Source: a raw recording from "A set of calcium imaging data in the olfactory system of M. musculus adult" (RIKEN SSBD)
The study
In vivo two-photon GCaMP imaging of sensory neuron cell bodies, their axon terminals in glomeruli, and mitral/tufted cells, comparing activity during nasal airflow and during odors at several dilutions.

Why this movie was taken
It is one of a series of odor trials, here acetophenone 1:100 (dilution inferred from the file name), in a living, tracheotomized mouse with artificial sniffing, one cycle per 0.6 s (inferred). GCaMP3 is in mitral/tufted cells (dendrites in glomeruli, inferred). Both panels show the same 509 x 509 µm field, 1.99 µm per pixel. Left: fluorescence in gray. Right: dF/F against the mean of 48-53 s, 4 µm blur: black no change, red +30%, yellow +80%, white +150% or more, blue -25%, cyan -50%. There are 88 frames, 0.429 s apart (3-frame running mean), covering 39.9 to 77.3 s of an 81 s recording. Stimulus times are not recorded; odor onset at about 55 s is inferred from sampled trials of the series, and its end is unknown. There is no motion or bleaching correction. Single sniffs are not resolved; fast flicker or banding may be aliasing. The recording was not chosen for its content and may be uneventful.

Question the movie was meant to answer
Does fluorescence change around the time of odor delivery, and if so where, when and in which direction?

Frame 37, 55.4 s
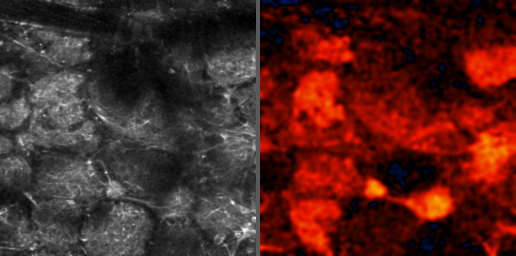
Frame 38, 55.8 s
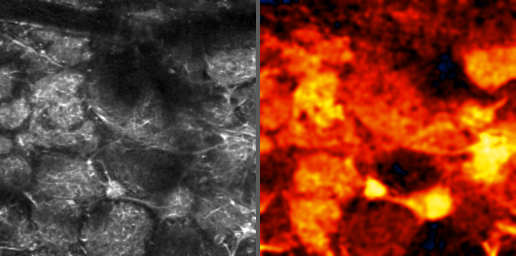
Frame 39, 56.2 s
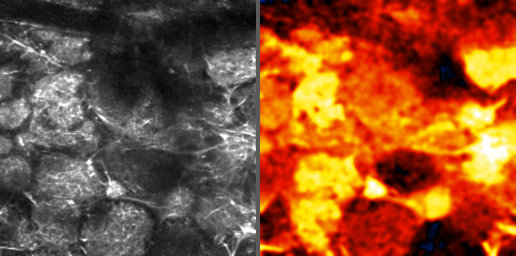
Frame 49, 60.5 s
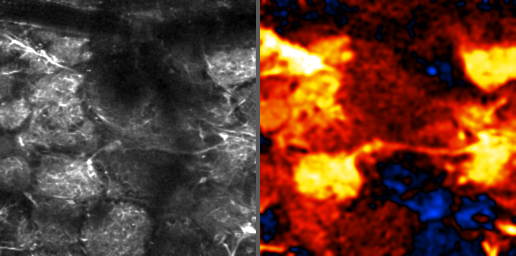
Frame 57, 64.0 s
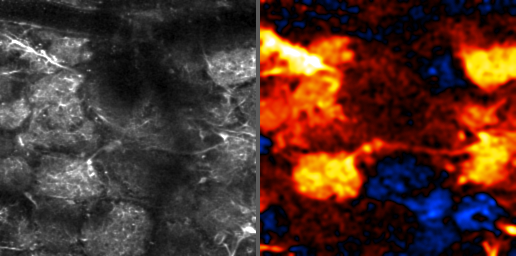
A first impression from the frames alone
A glomerulus weakly recruited and then suppressed by odor becomes a growing late responder. At 55.4-56.7 s this area stays dark amid strong neighbours, by 58-67 s parts are below baseline, and from 70.9 s it rises within a clear outline to nearly 20% by 77.3 s, still increasing. Continued growth 10 s after the probable offset is hard to fit to simple fast rebound. Slow disinhibition, slow sensory input from residual odor at low concentration, or a changed response to airflow are all possible. The earlier notes say the rise repeats but the suppression does not always, which weakens a strict rebound account.

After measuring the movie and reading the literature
One glomerulus brightens only after odor ends
In 3 of 3 trials from one field, a patch of the mouse olfactory bulb that hardly responds during a strong odor slowly brightens starting about four seconds after the odor probably ended, and it is still bright when the movie stops, but the cause was not tested.

The cause could not be tested: no air-only, lower-dose or sensory-terminal movie was available, and all three movies are repeat trials of one field with one odor and dose.

What is seen is simple. During acetophenone, one glomerulus stays nearly dark among neighbours that double their fluorescence. After they collapse at about 67 s (odor end is inferred), it slowly lights up. This happens in 3 of 3 trials: start 70.8-71.2 s, end level +25 to +33%, against a pre-odor SD of about 2%. It survives other baselines and raw display values. Drift is at most 0.2 px.

The first account was too strong in three places. The early bump is a near-constant 14-22% of surrounding signal, so 'weak recruitment' may be stray light. Suppression is only a few percent and changes with the baseline: clear in 1 of 3 trials. Growth at the end is clear in the main movie, slower in movie 5 and nearly flat in movie 6.

Some measurements cut against a clean picture. The surround is negative only below and beside; the strip above, beside a larger late glomerulus, is +10 to +15%. That strip does not grow while the target does, and the target's far half still reaches +22 to +32%, so stray light can add but not explain. Core contrast rises about 20%, so a slight focus change is not fully excluded. Averaging over three frames and light blurring cannot make a six-second rise, and the movie ends before the last responses peak.

The glomerulus belongs to a sequence. Four regions reach half-rise in the same order in 3 of 3 trials: about 68, 70, 72 and 73 s, the last two being lower bounds; the fourth is weak in movie 6.

My leading mechanism (35-40%) is falling odor concentration, because mitral/tufted glomeruli can switch from suppressed to excited with dose. The fast fall of strong glomeruli argues against much residual odor. Slow disinhibition or rebound (30%) is close; the data do not separate them, and my earlier argument from trial ranking does not survive a baseline change. Sensory off-responses (15%), airflow or state (10%) and artefact (5-8%) remain.

Off-responses and rebound are known here; the nearest paper I opened reports both in juxtaglomerular neurons, and mitral off-responses are known too. What may be new is only the repeatable seconds-long order in this field. The source paper was not found or read and may plot these trials. Lower acetophenone doses in the same field would decide.

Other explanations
1. Slow disinhibition or rebound, about 30%. For: a slight dip before the rise (baseline-dependent); the lower-right glomerulus recovers from about -26 to -33% over the same seconds in 3 of 3; rebound in 4 of 7 inhibited juxtaglomerular neurons. Against: deeply suppressed lower-right and small-lower regions do not exceed baseline by the end, though lower-right is still recovering; the known inhibited neurons resume rapidly. My earlier point that the least-suppressed trial rises most is withdrawn: the ranking reverses with another baseline.
2. Off-response already in sensory neurons, about 15%. Untested: no terminal imaging of this glomerulus. A check covers mixture antagonism, not single-odor offset.
3. Changed airflow-driven, spontaneous or brain-state activity, about 10%. For: airflow shapes basal glomerular activity. Against: locked in time to the odor in 3 of 3; flat before odor (largest 2 s step 3-4%). No air-only trial.
4. Artefact, about 5-8%. Stray light from the larger late glomerulus above could add to the rise: the strip between is +10 to +15% and the upper half of the core is brighter than the lower half. Against this as the whole cause: the strip does not grow while the core grows, and the lower half still reaches +22 to +32%. Slight focus change or blood-volume change is not fully excluded.

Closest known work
NEAREST OPENED: PMC3578271 (passages): mouse juxtaglomerular neurons with OFF responses locked to odor offset, and rebound above baseline in 4 of 7 inhibited neurons. Same: post-odor rises in the glomerular layer. Differs: single cells; no slow, glomerulus-by-glomerulus order in mitral/tufted dendrites.
PMC4219419 (passages): mitral cells occasionally show off-responses, and some responses keep growing during long odors. Differs: not a whole glomerulus rising after odor.
PMC11908152 (passages): mitral/tufted glomeruli with suppressed-to-excited and rising-falling dose responses; acetophenone among the odors. Differs: awake, doses compared; no hits for offset or rebound.
PMC6597857 (passages): inhalation-linked suppression in 8 of 93 mitral and 5 of 240 superficial tufted cell-odor pairs; differs: no offset passage returned.
PMC7335155 (passages): mixture antagonism in sensory neurons. PMC13116878 (passages): airflow and basal activity. PMC5890244 (passages): sister-cell diversity; nothing on odor offset. PMC4585128 (abstract opening only): habituation.
LEFT AS NEW: only the repeatable order and seconds-long delay of post-odor rises across four regions of one field.

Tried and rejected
Rejected as sole cause: lateral drift, repeated frames, saturation, whole-field gain (+0.6, +4.1, -1.3% at the end), display gamma and baseline choice (rise persists under all six combinations in 3 of 3), the 3-frame running mean and blur (too short for a rise of over 6 s).
Against my reading or unhelpful: moving the mask to 238 overlapping places gave 17, 4 and 8 places as bright as the target at the end, so its level is not unique; those places include other active regions, so this is not a clean null. Strip above is positive; core contrast rises about 20%; movie 6 is almost flat at the end; suppression depends on baseline. The first ring left out the positive upper side, so my first 'surround at -15%' was one-sided. In movie 6 the bottom region ends only +3 to +7%. Peak times for the large dark glomerulus are broad; half-rise times replace them.
A check stopped on a code error; its wrong registration sign was corrected in a check. Afterimage and off-response searches gave no direct report in titles and openings.

